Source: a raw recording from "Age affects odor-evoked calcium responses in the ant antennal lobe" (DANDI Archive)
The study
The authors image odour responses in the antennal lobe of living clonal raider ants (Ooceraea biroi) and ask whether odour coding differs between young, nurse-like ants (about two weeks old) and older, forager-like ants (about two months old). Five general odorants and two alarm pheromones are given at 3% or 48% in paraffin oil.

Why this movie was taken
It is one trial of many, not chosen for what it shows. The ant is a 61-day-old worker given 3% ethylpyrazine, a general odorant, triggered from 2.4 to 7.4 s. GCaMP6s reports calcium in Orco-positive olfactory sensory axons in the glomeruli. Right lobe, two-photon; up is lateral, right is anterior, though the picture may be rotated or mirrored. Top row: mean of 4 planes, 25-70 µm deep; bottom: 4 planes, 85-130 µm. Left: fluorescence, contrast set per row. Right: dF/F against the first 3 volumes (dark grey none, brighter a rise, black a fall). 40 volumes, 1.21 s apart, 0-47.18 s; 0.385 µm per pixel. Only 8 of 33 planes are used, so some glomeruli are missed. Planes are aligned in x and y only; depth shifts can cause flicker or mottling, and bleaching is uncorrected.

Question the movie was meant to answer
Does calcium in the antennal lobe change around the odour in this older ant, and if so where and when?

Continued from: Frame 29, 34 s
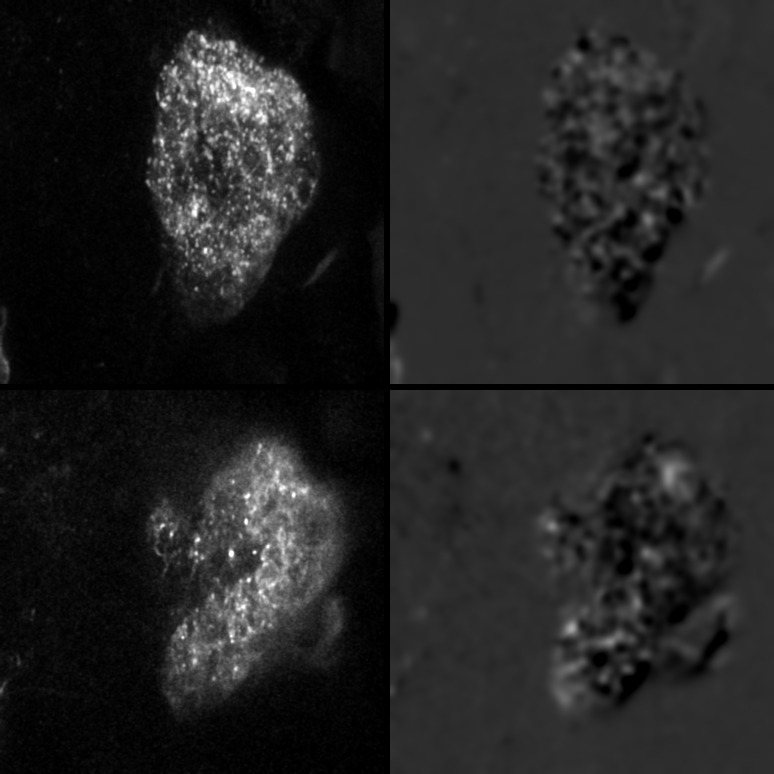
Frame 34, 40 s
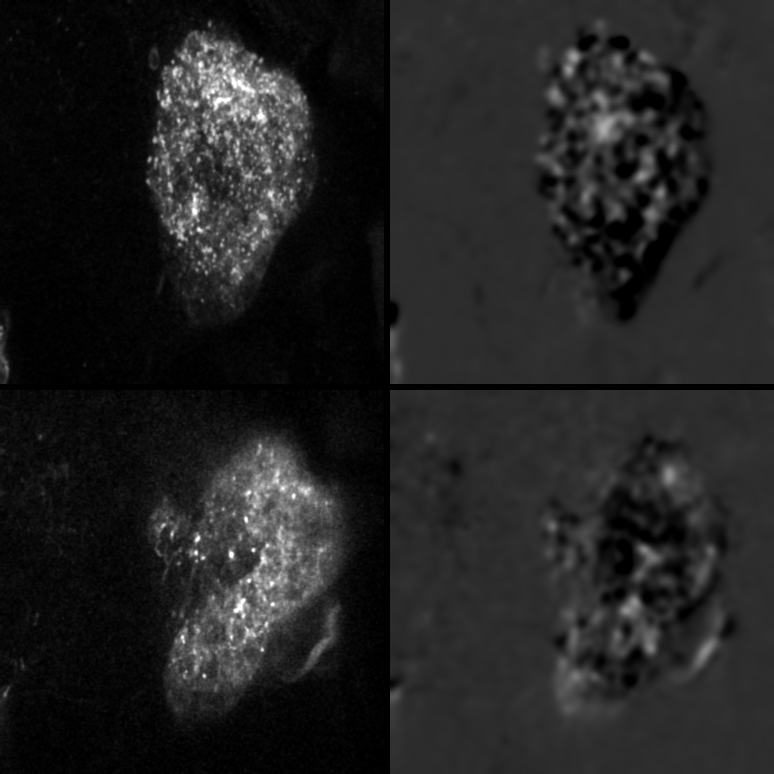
The brain is rocking between two recurring positions. The strand outside the lobe sharpens in the deep planes at 35, 38 and 40 s, fading from the shallow ones, and partly reverses at 36 s. Repeated muscle contraction or haemolymph pumping could drive this, but one volume per 1.21 s is too slow to give its true rhythm. The branched central deep rise strengthens at 35 and 40 s and weakens at 36 s, so it is probably the same tissue re-entering the planes rather than axons firing.

The lateral deep glomerulus's rise stays through both positions, about 32 s after the odour ended, though it narrows to a compact core by 38 s. The rocking alone does not explain it; sustained firing or a slower depth drift still could. At 40 s a shallow lateral patch, faint before, brightens as the anteromedial rim and anterior edge turn strongly dark. That timing points to movement unless the patch outlasts it.

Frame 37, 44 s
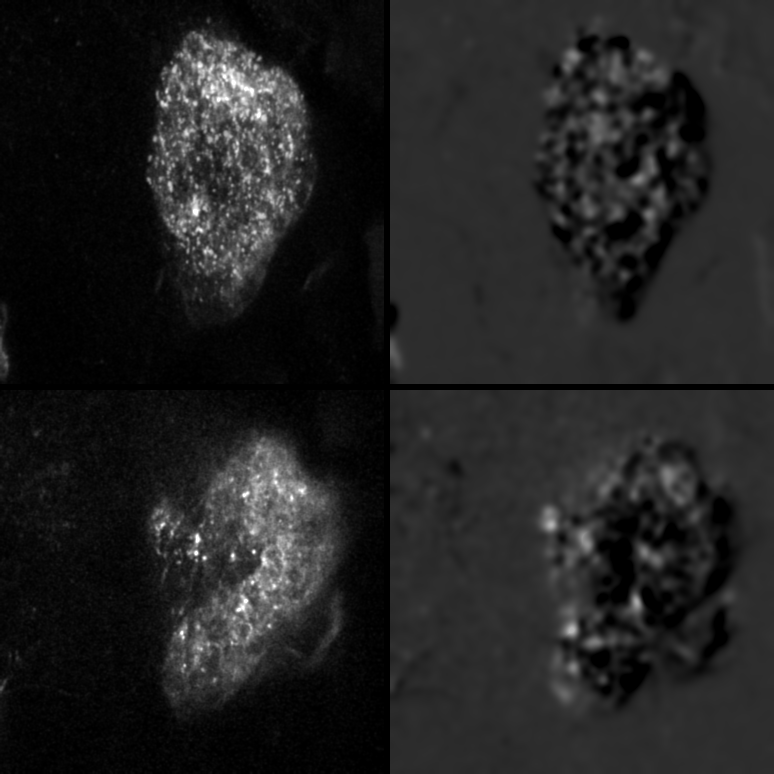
The antennal lobe swings to a new position, and the sensory axons in the lateral deep glomerulus keep a rise of about 35-50%, now about 36 s after the odour ended. The rise is a compact core at 40-41 s and softens by 42 s into a glomerulus-sized oval. The deep medial tip still glows through 42 s, and by 44 s it is only somewhat weaker and more patchy, so the two rises still run together and one standing depth offset could lie behind both. Local calcium remains possible, but a response to the odour is unproven, because the patch's shape still changes with position.

At 44 s the deep anterior edge turns strongly dark while points along the posterior side brighten, as if the lobe shifted backward or tilted. The posterior spot brightens with them, where the 13-16 s rise stood. The strand blurs in the deep planes and returns to the shallow ones, and the branched central rise weakens at 42 s only to return in part at 44 s, again consistent with movement. The shallow lateral patch drops sharply at 41 s, partly returns at 42 s and weakens again by 44 s. It flickers with the shifts instead of holding steady, which points to displaced tissue.

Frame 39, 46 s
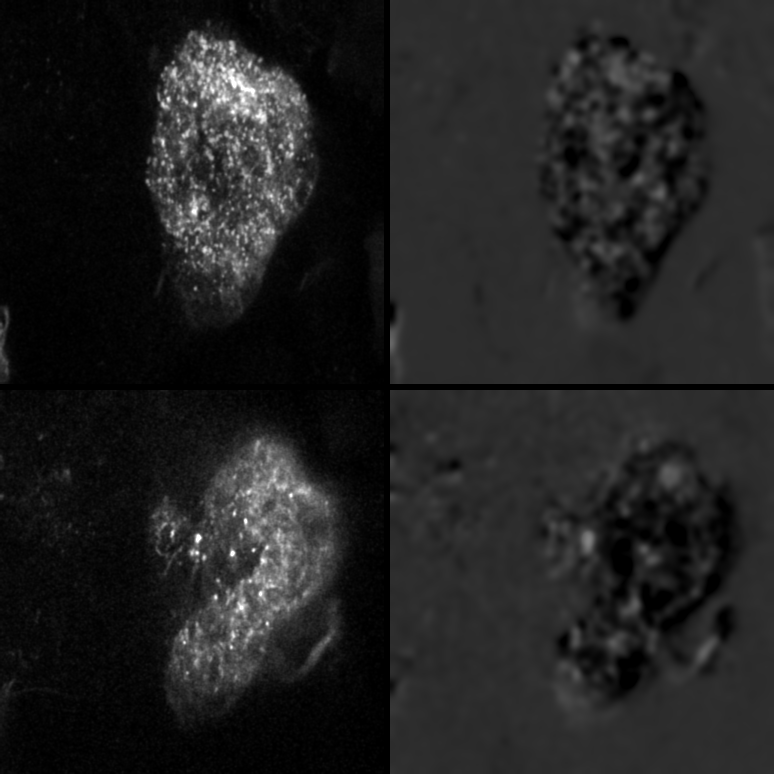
The antennal lobe swings back from its 44 s position, and the sensory axons in the lateral deep glomerulus keep a weaker rise, now about 38 s after the odour ended. The outer bright points along the deep posterior side fade with the recovery, so they were probably displaced tissue. One posterior spot stays bright through 45 and 46 s, at the site of the 13-16 s rise, so its axons may again hold some calcium, or its bright terminals may simply be in focus. The shallow mottling eases and the anteromedial rim begins to lighten at 46 s, though it stays dark. The strand sharpens in the deep planes while fading from the shallow ones by 46 s, returning to one of its two usual positions.

The lateral rise is a bright core within an oval at 45 s and a smaller, dimmer disc at 46 s, down to about 27% from roughly 44%. It weakens as movement eases, so displacement probably supplied part of it, though falling calcium would look similar. A soft glow remains at the deep medial tip, so a standing offset is still possible. The shallow axons still show no lasting patch, and nothing here ties activity to ethylpyrazine.

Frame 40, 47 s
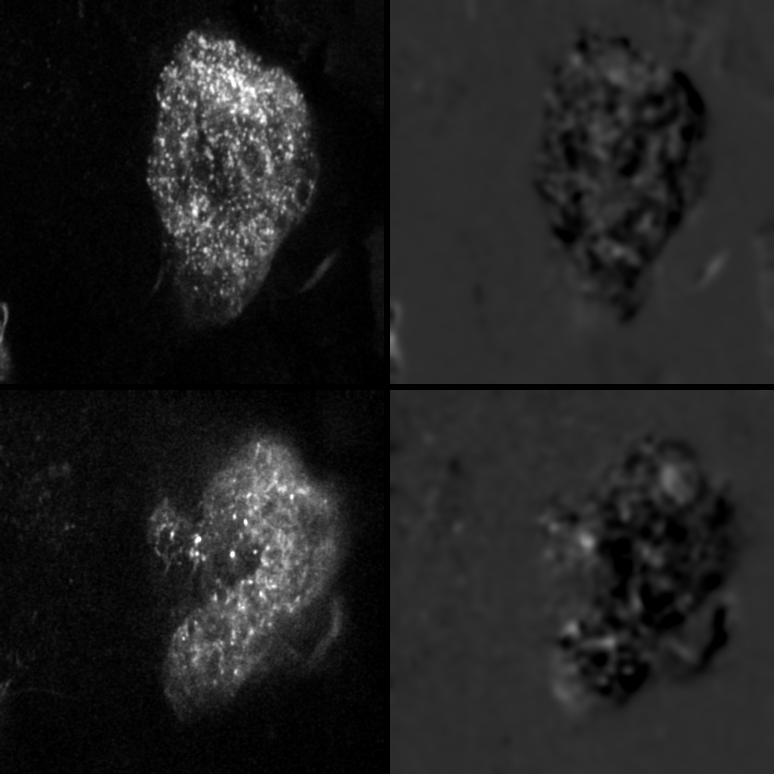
The brain rocks back once more, and the sensory axons in the lateral deep glomerulus end the trial with their rise still present but weaker, about 40 s after the odour stopped. The strand outside the lobe returns to the shallow planes while its former deep position turns dark, and in the same volume the patch regrows from a small disc to a larger oval. Its brightness barely recovers, from about 27% to 32%, well below the 66% reached at 16 and 24 s. Part of the dimming at 46 s was therefore a different slice through the same region. Even allowing for the dimming of the tissue around it, though, the rise has fallen by about a quarter since 24-33 s, so its calcium may be slowly declining. The posterior spot also stays raised.

The persistence fits sustained firing or a lasting depth offset, and the deep medial tip still glows as an offset would predict. No clear rise appeared during ethylpyrazine, and the shallow axons never formed a lasting patch. The only candidate responses are therefore late and deep, chiefly the lateral glomerulus from about 8 s, and this trial alone cannot tie them to the odour. Missed glomeruli or weak signals hidden by movement remain possible.

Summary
Odour receptor neurons on the antenna send Orco-positive axons into the antennal lobe, where firing opens calcium channels at terminals grouped in glomeruli. GCaMP6s reports that calcium. Before the odour (0 s), the dF/F shows only fine mottling. During ethylpyrazine (2.4-7.4 s), no clear glomerulus-sized rise formed at either depth, although the deep tissue began to drift from about 4 s.

At about 8 s, just after the odour ended, the shallow planes shifted abruptly and a compact rise of about 25% appeared in the lateral deep lobe. It reached 37% at 13 s, when a posterior deep ring, a small shallow ring and a faint shallow anterior patch were also present; the shallow ones were gone or doubtful within a few volumes. The lateral rise peaked near 66% at 16 and 24 s, stayed at roughly 40-65% to about 41 s and ended near 30%, always in the same place. Meanwhile the brain shifted and deformed repeatedly, with a strand outside the lobe trading between shallow and deep planes, notably from 34 to 47 s. Sustained firing could explain the lateral rise, but so could a lasting depth offset.

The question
The movie answers this partly. It shows no convincing calcium response while the odour was on. The best candidate is one lateral deep glomerulus, from about 8 s to the end (13, 24, 34 and 47 s). For calcium: it kept its place, stood out while the surrounding tissue was back near its starting pattern at 13 s, did not follow the size of the displacements and declined slowly late in the trial. Against: it appeared and jumped with movements, changed shape with brain position, and coexisted for long periods with a glow at the deep medial tip.

Comparison trials make a late response more plausible. A second 3% ethylpyrazine trial in this ant and trials in two other ants also show compact deep rises that start at about 8-11 s and last, as does one ant given 48% alarm pheromone. This suggests that odour arrives late after the trigger or that responses build slowly. With 3% isopropanol, this ant's lateral site did not rise. The match is imperfect: in the repeat trial the lateral rise was weaker and centred about 6 µm away, and isopropanol gave its own early rise that faded near the centre. A late response is therefore plausible but unproven. Weak responses hidden by movement, or glomeruli between planes, could be missed, and one trial cannot represent older ants.

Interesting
1. The lateral deep rise outlasted the odour by about 40 s, falling by roughly a quarter late on. One receptor's axons may fire persistently, respond to lingering odour or be spontaneously active. In flies, odour pulses of 5 s add a delayed calcium component from internal stores (PMC3226658), but nothing here reports that. Confidence in calcium is moderate; in a link to the odour, low to moderate. Repeated odour and paraffin-oil trials, imaged as full volumes with a calcium-insensitive marker, would test these.

2. The posterior deep site formed a ring at 13 s, a brighter spot at 16 s, and rose again by 44-47 s. In this ant's repeat ethylpyrazine trial the same site brightened more than threefold from about 11 s, and with isopropanol it rose slightly, then faded. Its axons therefore probably do change their calcium, perhaps spontaneously. Because its bright terminals also move in and out of focus, confidence that the changes in this trial are activity is low to moderate. Blank trials and depth-corrected imaging would separate odour, spontaneous activity and focus.

3. Deep tissue began drifting during the odour, the shallow lobe moved strongly just after it, and the brain then rocked repeatedly. Muscle contraction or haemolymph pumping could drive this. I am confident of movement, not of its cause or any link to odour. Fast imaging with simultaneous muscle or heartbeat recording, across odour and blank trials, would test both.

